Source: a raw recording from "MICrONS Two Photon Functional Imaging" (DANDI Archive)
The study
Excitatory neurons in about a cubic millimetre of one male mouse's visual cortex, where the primary visual area meets three higher visual areas, were imaged with a two-photon mesoscope over several days (P75 to P81). The same tissue was later reconstructed by electron microscopy, to ask how neurons' visual responses relate to their synaptic wiring.

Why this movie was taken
It is a raw excerpt of one of many scans collected to sample visual responses; it was not chosen for any event. The mouse is awake and head-fixed on a treadmill. Single grey panel: GCaMP6 in excitatory neurons, brighter as calcium rises with firing. One plane, 290 µm deep, 1100 x 620 µm, 2.5 µm per pixel; 188 frames about 0.32 s apart, 0 to 59.39 s. Screen: film excerpts to 3.7 s and 3.8 to 13.7 s; rendered 3D scenes 13.8 to 23.8, 23.9 to 33.9 and 34.0 to 43.9 s; drifting oriented noise 44.0 to 59.0 s and from 59.1 s. Treadmill speed reads 0.0 cm/s throughout; mean pupil radius is 15 to 19 camera pixels. Two raw frames are averaged per frame, with slight smoothing and fixed contrast; motion and bleaching are uncorrected. The picture may be rotated or mirrored.

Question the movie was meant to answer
Which cells in this plane change in brightness, when, and does this relate to what is on the screen?

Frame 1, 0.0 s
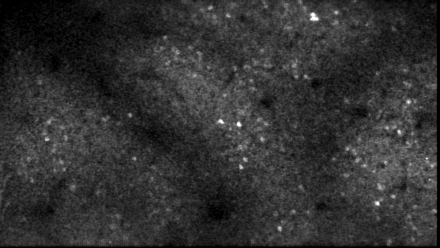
This plane cuts through excitatory neurons of mouse visual cortex at a depth that probably lies near the layer 2/3 to layer 4 border. These cells receive visual drive relayed from the retina through the thalamus, along with local and inter-areal input that inhibitory neurons, unlabelled here, keep in check. When a neuron spikes, voltage-gated channels admit calcium, GCaMP6 binds it and brightens within a few hundred milliseconds, then fades more slowly, so each cell reports a smeared record of its recent firing. Film, rendered scenes and drifting noise will test which cells prefer which images; arousal matters too, though the mouse is sitting still.

At this moment, during a film excerpt, activity looks sparse: a few somata stand out strongly, including a pair near the centre of the field, a tight cluster at one edge and a scattering in the close-up, while most neurons barely rise above the neuropil, the diffuse glow of dendrites and axons. Sparse firing is typical of these layers, but one frame cannot separate recent spiking from high resting calcium or strong indicator expression. The small dark holes are probably blood vessels, and the broad dark bands probably shadows of surface vessels, so dim cells there are not necessarily silent.

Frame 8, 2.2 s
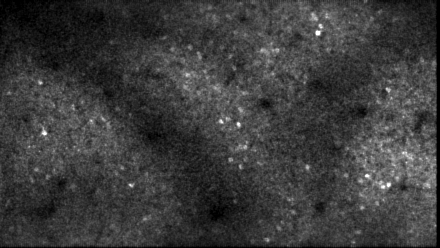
The active ensemble turns over within about two seconds while the film excerpt continues. Cells bright at the start, including the tight cluster at one edge and several in the close-up, fade over the first second or more, so their glow was at least partly calcium left from recent spikes, now being pumped out. From about 1.6 s a different set rises: a small group of neighbouring somata in the close-up climbs over two or three frames, a neuron beside the fading edge cluster becomes bright, and another lights up in the opposite flank by 2.2 s.

After dimming slightly for the first second, the neuropil brightens across the whole plane from 1.3 to 2.2 s, by roughly 40 to 60% in the flanks and upper region and about 20% in the centre, suggesting a shared rise in synaptic and axonal activity. New film content could drive this, but so could a shift in internal state; one pass cannot decide. Vessels and the central pair hold their places, arguing against sideways movement. That pair stays bright, consistent with sustained firing or high resting fluorescence.

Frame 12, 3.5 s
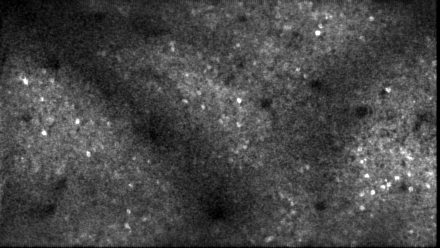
Neurons in both flanks are joining in one after another during the same film excerpt, rather than as a single burst. In the flank opposite the close-up, one soma starts to brighten by 2.5 s, a second by 2.9 s, a third by 3.2 s and a fourth only at 3.5 s, each within a frame or two, as expected when a short run of spikes loads GCaMP6 with calcium. Staggered onsets fit cells tuned to different features of a moving scene, though internal state could also contribute. Neuropil there is already climbing steadily from 2.2 to 3.2 s, before most of these somata peak, and it rises across the rest of the plane too, so shared input probably leads. In the close-up flank, several more somata join the active group by 3.2 to 3.5 s.

The central pair now fades while a neighbour brightens, so its earlier glow was mostly sustained firing, not high resting fluorescence. One pyramid-shaped neuron remains bright throughout, which could reflect repeated firing or high baseline.

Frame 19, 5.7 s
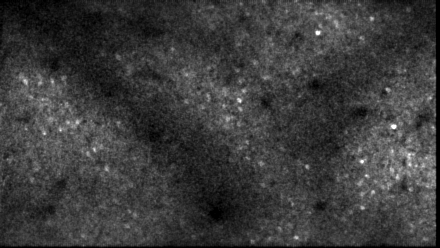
The ensemble recruited during the first film clip is now going quiet, around when a new clip begins at 3.8 s. In the densely active flank, most somata are still bright at 3.8 s and then dim gradually until 5.7 s. The late recruits in the opposite flank decline at different rates: the earlier ones have lost a third to half of their peak signal by 5.1 s, while two of the others still hold about three quarters of theirs and fade further by 5.7 s. This slow decline is what GCaMP6 should show when spiking drops and calcium is pumped out. The neuropil peaks at 3.5 s and then dims across the whole plane, so shared synaptic and axonal activity probably fell too. Loss of the preferred images could explain this, but so could adaptation or a change in state.

One neuron does the opposite: barely visible at 4.1 s, it is bright at 4.4 s and stays so through 5.7 s, probably by repeated firing. Its onset about 0.6 s into the clip fits a response to new content, though one trial cannot prove it. A soma nearby also outlasts its fading neighbours. The pyramid-shaped neuron seen earlier has dimmed, so much of its glow was firing.

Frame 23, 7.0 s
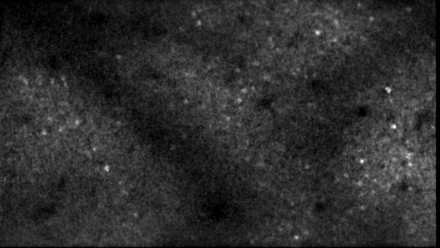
The population keeps quieting during the second film clip, while a few neurons fire against the trend. Across the plane, the neuropil falls by roughly a quarter to a third from 5.7 to 7.0 s and most earlier active somata dim, consistent with less shared synaptic and axonal activity and continued calcium clearance. In the flank opposite the close-up, one soma instead climbs through the interval and is clearly bright by 6.4 to 6.7 s, its glow forming a crescent beside a dimmer centre, as expected because GCaMP6 is largely kept out of the nucleus. In the close-up flank, a neuron beside a small vessel, active during the first clip and then fading until 6.0 s, rebounds to nearly its earlier brightness by 7.0 s, as a second bout of spiking would produce, while one of the brightest somata of 5.7 s slowly declines, so its firing has probably slowed.

These separate onsets within one clip fit neurons picking out different moments of the film, but spontaneous firing is possible. The vessels keep their places and contrast, so movement is unlikely to explain the dimming.

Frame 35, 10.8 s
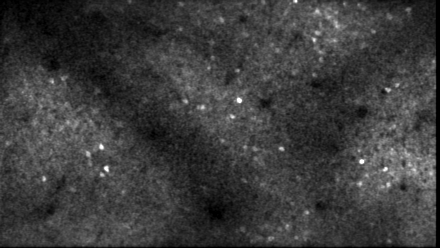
The population reverses its quieting midway through the second film clip, recruiting neurons in all the bright regions. Neuropil is lowest around 7.3 to 7.6 s, and few somata are active until about 8.6 s. In the flank opposite the close-up, one soma then turns on by 8.9 s and stays bright through 10.2 s, longer than a brief burst would usually leave GCaMP6 glowing, so it probably kept firing. Its neighbour, the neuron that climbed there in the previous interval, dims until 9.2 s, then climbs again to its brightest at 10.8 s, as a second bout of spiking would produce.

Between 9.5 and 10.2 s a central neuron and several somata in the close-up flank brighten in quick succession, and by 10.8 s two more neurons join beside the re-firing one as neuropil rises across the whole plane. No clip starts here, so the trigger was probably a change within the film, or a shift in arousal without running.

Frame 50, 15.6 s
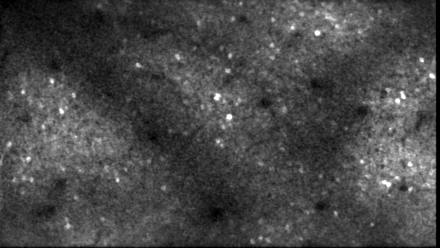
The cortex hands over from one active ensemble to another as the rendered scene replaces the film at 13.8 s. Recruitment was already building: by 13.3 s several neurons low in the close-up flank are bright, amid strong neuropil, so the film or internal state drove that wave. Meanwhile the brightest somata of 10.8 s fade in the opposite flank, and one long-bright close-up soma declines slowly as its firing probably eases.

At 14.0 s the film-era neurons still glow, as expected from GCaMP6's slow decay. By 14.6 s many are dimming while a central neuron and one close-up soma brighten; by 15.6 s a tight trio beside a vessel, two neurons at the field edge and others in the centre and opposite flank stand out. Within two seconds of the switch the pattern of active cells bears little resemblance to the one just before it. Neuropil dips at first, then rises in every region from about 15 s, so shared input follows the first new cells rather than leading them. This timing fits a response to the new scene, although arousal could contribute.

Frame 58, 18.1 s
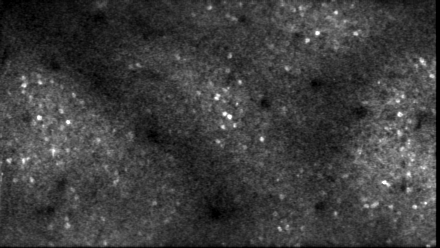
The rendered scene now drives a wave of recruitment that peaks about three seconds after its onset and then eases, while individual neurons join at different moments. In the close-up flank, one soma brightens sharply by 16.2 s and a second above it only by 16.8 s; the first is dimming by 17.8 s, whereas the second stays prominent to 18.1 s, mainly because it started later, since both then fade at a similar rate. A string of neurons along that flank's margin fills in from 16.5 to 17.2 s. The neuropil there is strongest around 16.2 to 17.2 s and clearly weaker by 18.1 s, and it falls across the whole plane, so shared synaptic and axonal activity probably dropped while somatic calcium was still clearing.

Central neighbours join the already active pair by 17.2 s. In the opposite flank, two somata light up only by 17.8 s, as the close-up flank quiets. Such staggering fits differing tuning or receptive fields, although arousal could set the shared component. The bright pair beside a vessel persists, suggesting repeated firing or high baseline.

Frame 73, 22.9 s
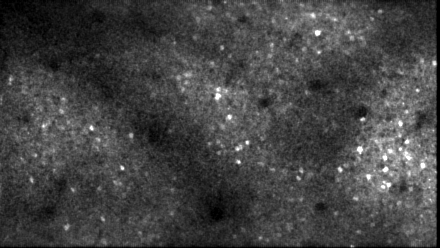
The cortex shifts its activity between regions within the same rendered scene, ending in a surge that spares only the flank opposite the close-up. The bright pair beside a vessel in the close-up flank fades by about 20 s, so its persistence was mostly firing rather than high baseline, and one soma at that site flares again at 21.3 s before declining. A neuron at that flank's margin brightens by 19.1 s and stays bright to 22.9 s, probably through repeated spiking, while another turns on by 21.3 s and also persists.

Recruitment then accelerates: from 21.0 to 22.9 s neuropil rises by roughly a third to a half in the close-up flank, the centre and the upper region, with about ten close-up somata newly bright by 22.9 s and many central ones joining. The opposite flank instead loses about a tenth of its neuropil signal and several earlier active somata. This regional split argues against a purely uniform arousal effect; scene content reaching particular receptive fields, amplified by local excitation, is plausible.

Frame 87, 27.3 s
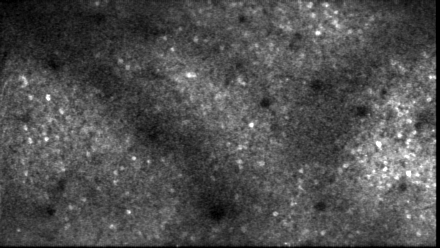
The close-up flank's surge of strong somatic firing peaks around 23.5 s, just before the second rendered scene starts at 23.9 s, then gives way to a more diffuse regime. Most of its somata dim progressively from 24.5 to 26.7 s, many to about half, as expected when spiking falls and calcium is pumped out, yet the neuropil there stays nearly level. The soma beside the vessel fades while the vessel stays well defined, so its earlier glow was probably mostly firing, not focus.

One neuron is only faint at 23.5 s, bright at 24.5 s and still bright at 27.3 s, probably through repeated spiking across the new scene. Another, near the vessel, appears by 25.1 s and is gone by 26.7 s, as a brief burst would leave it.

By 27.3 s the neuropil brightens across the plane, and the close-up flank holds many weakly active somata but few strong ones, while the opposite flank has gained neuropil signal and several active cells. This suggests widely shared input with little strong local spiking, from scene content or arousal.

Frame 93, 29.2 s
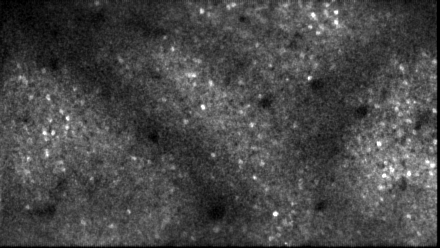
The diffuse regime resolves into a sparser one: shared input wanes while selected neurons keep or start firing. In the close-up flank, neuropil stays high until about 27.9 s, then falls steadily to 29.2 s, and the other regions follow the same course. That gradual, plane-wide rise and decay is what a real wave of synaptic and axonal activity should look like.

Two somata there outlast it with little dimming, probably through continued spiking. A neighbour brightens by 28.6 s and persists as the neuropil drops, and neurons at the field edge also stay active. Elsewhere, a central neuron turns on by 27.6 s and another, lower in the field, climbs until about 28.3 s; both remain bright. The opposite flank swaps cells: one soma fades while a small cluster joins between 27.9 and 29.2 s.

No scene starts here, so changing content within the rendered scene or internal state could drive the turnover.

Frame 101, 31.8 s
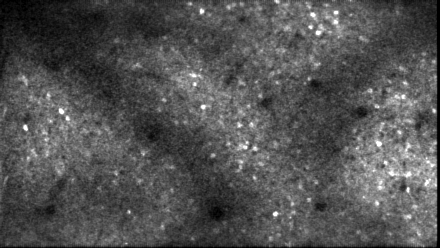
The flank opposite the earlier surge replaces its loose cluster with a few strongly firing neurons. The group that joined by 29.2 s fades by 30.2 to 30.5 s, so its spiking probably eased and calcium was pumped out. Three somata then switch on singly: one that had dimmed rebounds at 30.5 s, a barely visible one flares within a frame at 30.8 s, and a third beside the first is bright by 31.4 s. All remain strong at 31.8 s, as bursts or continued spiking would leave them.

Neuropil bottoms out near 30 s across the plane and then recovers. It gains only about a fifth in this flank, which suggests selective drive rather than a large wave of shared input. By contrast, several central somata brighten by 31.8 s as neuropil climbs by about a third in the centre, the upper region and the other flank, so shared input is probably rising more there.

The same rendered scene continues, making changing content or internal state plausible triggers. The staggered onsets point to separate firing in single cells rather than to movement of the tissue.

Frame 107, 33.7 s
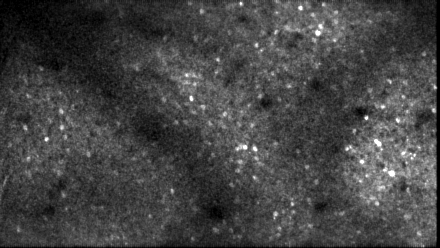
The cortex repeats its earlier sequence near the end of the second rendered scene: shared input falls while a few neurons carry strong local firing. In the flank opposite the earlier surge, the three strongly active neurons dim from 32.1 s onward, as expected when spiking slows and calcium is cleared; one of them fades fastest and is near background by 33.3 s, while the other two keep half or more of their signal. Two nearby somata replace them from 32.4 to 33.0 s and outlast the falling neuropil, the lower one still bright at 33.7 s. The fading and the rises are each spread over several frames, as calcium clearance and renewed spiking would be.

In the surge-prone flank, neuropil is high until about 32.7 s; several somata then intensify by 32.7 to 33.0 s and stay bright as it dims. A central group, prominent by 32.1 s, also persists, probably through continued spiking.

Neuropil weakens across most of the field by 33.7 s, before the next scene begins, so changing content within this scene or declining arousal could explain the drop.

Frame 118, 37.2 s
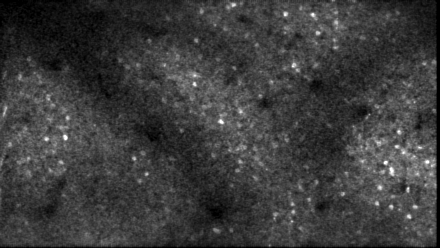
The cortex gradually exchanges part of its active ensemble over the first three seconds of the third rendered scene, which begins at 34.0 s as the previous wave is still subsiding. In the flank opposite the surge-prone one, a soma brightens at 34.3 s and another strengthens by 34.9 s as the long-bright neuron from the previous scene dims. Neuropil there rises from 34.3 s and elsewhere by 34.9 to 35.6 s, and several more somata join, so shared synaptic input probably increased with the new content. Most of these recruits then fade, while one barely visible neuron flares between 35.9 and 36.5 s and stays bright, as a strong burst or continued spiking would leave it.

The central group carried over from the last scene loses a third to half of its signal by 35.6 s and most of it by 37.2 s. In the surge-prone flank, the brightest pair dims and neurons lower down take over from 35.6 s, so firing moves between cells before neuropil there begins to fall after 35.9 s.

The timing allows a response to the new scene, but the exchange is slow and overlaps a decline that had already begun, so continuing state changes explain it about as well.

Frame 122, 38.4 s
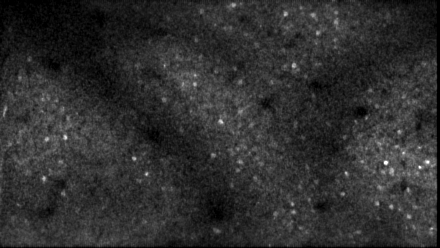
The cortex enters another quiet phase about four seconds into the third rendered scene, with shared drive falling while a few neurons keep firing. Neuropil dims step by step in every bright region from 37.2 to 38.4 s, losing about a quarter of its signal, so synaptic and axonal activity probably dropped broadly. In the surge-prone flank, most of the lower somata that took over after 35.6 s fade over the same second, as does one beside a vessel, consistent with less spiking and ongoing calcium clearance.

One soma there does the opposite, strengthening by 37.5 s and staying bright to 38.4 s while its immediate neighbour fades, so continued spiking is likely. A second, near the field edge, appears by 38.1 s and strengthens. In the opposite flank, the neuron that flared near 36 s weakens as another lights up at 38.4 s.

With no scene change here, scene content, adaptation or lower arousal could explain the decline. Its even, plane-wide course fits falling activity better than movement.

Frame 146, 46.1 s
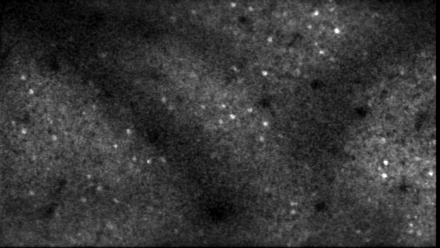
The cortex falls quiet, briefly reactivates, falls quiet again, then assembles a largely different ensemble after the rendered scene gives way to drifting noise at 44.0 s. Neuropil and most somata dim to a low at about 40.0 to 41.0 s. From 41.0 to 42.2 s, still within the scene, cells in one flank and then central neurons, a pair of upper neurons and cells in the other flank brighten. Neuropil drops back to an equally low level by 43.2 s and stays there across the switch to noise until about 44.8 s, while these somata fade more slowly, probably as spiking slows and calcium is cleared.

In the upper region, one neuron appears by 44.8 s and strengthens by 46.1 s, when central and upper cells join widely and neuropil recovers. The long-bright central soma is now faint while a close neighbour is bright, so the active cell has changed. The new cells appear over the first two seconds of the noise, which fits tuning to its orientation or motion, but arousal could explain the field-wide rise.

One neuron in the surge-prone flank stays bright throughout, across both stimuli, suggesting repeated firing with little dependence on image type.

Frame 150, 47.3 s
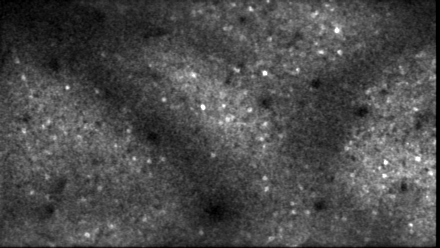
The cortex deepens its recruitment about three seconds into the drifting noise, as shared input rises and individual neurons take turns firing. A central neuron that is faint at 46.1 s brightens at 46.4 s, is among the strongest cells by 46.7 s and stays bright to 47.3 s, so repeated spiking or a strong burst probably loaded it with calcium. The neighbour that led the central group at 46.1 s dims after 46.4 s. Lower down, another neuron flares at 46.4 s and then declines slightly, as after a briefer burst.

In the brighter flank, one soma strengthens by 46.7 s and persists, while both members of an already active pair hold most of their signal, so their spiking probably continues. Neuropil climbs in all the bright regions, most steeply between 47.0 and 47.3 s, and gains most in the centre, where more somata light up as it does.

The staggered onsets fit tuning to changing orientation or motion, while the field-wide rise could also reflect arousal.

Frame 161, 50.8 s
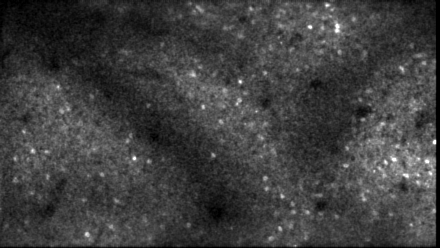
The cortex reaches a plane-wide crest of shared input at 47.6 s, then lets it subside while activity passes from the central group to other neurons as the same drifting noise continues. Neuropil peaks together in every region, falls by roughly a tenth to a quarter by 48.6 s and returns only partly around 50.2 s. The strong central neuron of 47.3 s stays bright to about 49.5 s and then dims, while its upper neighbour fades more steadily, as expected when spiking slows and calcium is cleared. Lower down, a faint soma flares by 48.0 s and decays over the next three seconds, resembling a single short burst. Although central neuropil recovers least, one neuron there emerges at 48.6 s, strengthens by 49.5 s and remains bright; two close neighbours join by 50.2 s.

Elsewhere, an upper soma gains an active partner by 49.5 s, and the brighter flank recruits a dense cluster, most obvious at 50.2 s, amid strong neuropil. The common crest could come from the stimulus or from arousal, but the handover between cells fits changing orientation or motion engaging differently tuned neurons, perhaps amplified by local excitation.

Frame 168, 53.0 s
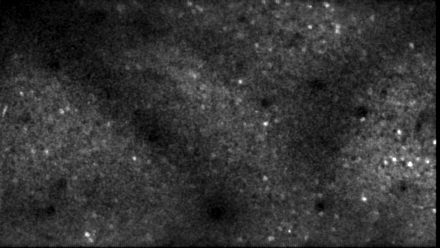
Shared input crests once more across the plane and then drains away, while selected neurons in the brighter flank hold on. Neuropil peaks together in all regions at about 51.5 s and falls by roughly a third to 53.0 s, somewhat less in the brighter flank, so synaptic and axonal activity probably dropped broadly. Within the dense cluster, one soma barely distinguishable at 50.8 s lights up by 51.1 s and keeps strengthening to 53.0 s, whereas a neighbour just below it fades by about 52 s. A soma that brightens while the neuropil falls is probably still spiking, since slow calcium clearance alone would only let it fade.

New neurons also join during the decline: one beside a vessel brightens by 51.5 s, a central neuron and another above the cluster by 52.1 s, and one below the cluster by 53.0 s. The active upper pair meanwhile dims.

The same noise continues, so changing orientation or motion could select these cells, with adaptation or falling arousal lowering the shared component. Vessel outlines change, so slight movement may contribute, but it cannot easily explain the staggered, lasting onsets.

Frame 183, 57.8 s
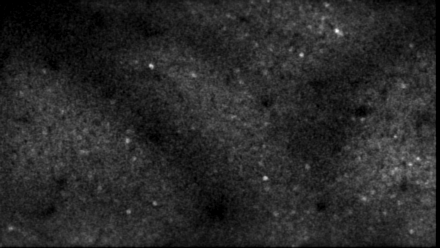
The cortex regains shared input in two short pulses, then falls quiet before the noise segment ends, as individual neurons hand over firing. Neuropil reaches a low at about 53.4 s, rebounds across the bright regions at 54.0 s, dips again near 54.9 s, returns at 55.6 to 55.9 s and then falls steadily to 57.8 s.

The dense cluster does not recover with it. Most members dim by 54.6 s, while its strongest soma stays bright to 55.3 s and then fades, probably because it kept spiking longest. A lower central neuron that had dimmed by 53.0 s brightens again by 54.0 s and remains bright as the one above it fades, as renewed spiking would produce.

By 56.2 s, new somata appear in the opposite flank, mostly fading soon after, and two emerge in the upper and central regions. One of these strengthens as the neuropil drops, suggesting selective spiking. Changing orientation or motion could choose these cells, with adaptation or lower arousal reducing shared drive.

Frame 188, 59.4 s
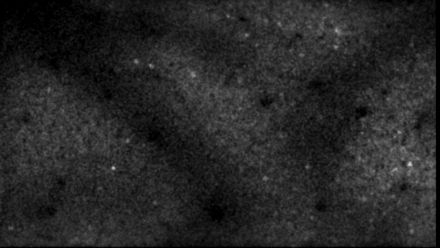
The cortex stays quiet as the noise segment ends, with low, fairly steady neuropil, while firing passes between a few neurons. The somata that stood out at 57.8 s in the upper and central regions dim over the next second or so, as expected when spiking eases and calcium is cleared. In the flank opposite the close-up, a neuron first appears at 58.1 s, peaks by 58.4 to 58.8 s and remains bright. One in the close-up flank strengthens by 58.4 s and also persists, probably through a strong burst or further spikes; its neighbour flares then and fades. An upper neuron emerges from 58.8 s beside a fading one.

These onsets precede the new noise at 59.1 s, so it cannot have triggered them, and the recording ends too soon to judge the response to it. Across this minute, selective firing is clear, but single presentations cannot separate image preference from spontaneous activity or arousal.

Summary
Excitatory neurons in this plane of visual cortex combine visual, local and inter-areal input, and when they spike, calcium enters and GCaMP6 brightens, then fades over a second or more. Throughout the movie a small, changing set of somata fired above a neuropil signal that rose and fell almost together across the plane. Film-era ensembles formed by 3.5 s, quieted to a low near 7.5 s, and regrew by 10.8 s. The first rendered scene (13.8 s) brought a different ensemble, with recruitment strongest around 16.2 to 17.2 s; near 23 s most of the plane surged as one flank dimmed slightly. Shared input was highest at 27.6 and 32.4 s, with selected neurons outlasting it at 29.2 and 33.7 s. Activity was low at 40 to 41 s and again at 43 to 45 s, climbed to a plane-wide peak at 47.6 s during drifting noise, ebbed in smaller waves to 56 s, and was sparse and dim by 59.4 s. Inhibition probably keeps firing sparse, but it was not imaged.

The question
Partly answered. Which cells change, and when, is clear: the brightest somata differ at 0.0, 10.8, 29.2, 46.1 and 59.4 s, and many onsets take one or two frames. The screen probably sets part of which cells fire. The active pattern was largely replaced within about two seconds of the switches from film to rendered scene (13.8 s) and from scene to noise (44.0 s), whereas the switches at 3.8 and 34.0 s, within one type of image, brought no more turnover than usual. Three other recordings of this mouse point the same way: taken together, changes of image type are followed by more turnover than changes within a type. How strongly the whole plane is active follows the screen poorly, with large rises at 10.8, 22.9, 31.8 and 42.2 s in mid-stimulus, where content within the clip or internal state could be responsible. Each stimulus was seen once here, and the last noise segment is too short to judge.

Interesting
1. A minority of somata outlast or oppose the neuropil. Most active cells dim with it, but some brighten as it falls (37 to 38 s, 51 to 53 s, 56 to 56.5 s), which slow calcium decay cannot mimic. Local excitation or strong tuned drive may sustain them. Fairly sure; test by spike deconvolution with neuropil subtraction, or simultaneous electrical recording.

2. Flanks can briefly move oppositely. From 21 to 23 s one flank lost about a tenth of its neuropil signal as the rest of the plane gained a third to a half, although over the minute all regions stay closely correlated. They may represent different parts of the visual field or belong to different visual areas. Fairly sure of the split, unsure of its cause; test by retinotopic mapping and repeating the same clip.

3. Field-wide quiet phases occur within a stimulus, without running (near 7.5, 40 to 45 and 58 s). Bleaching does not explain them, since activity recovers and the last is no dimmer than the one near 44 s. Arousal is an incomplete explanation: the pupil was smallest near 42 to 45 s but relatively large in the other two. Adaptation or film content remain possible. Test by correlating neuropil with frame-by-frame pupil size across repeats and during a grey screen.

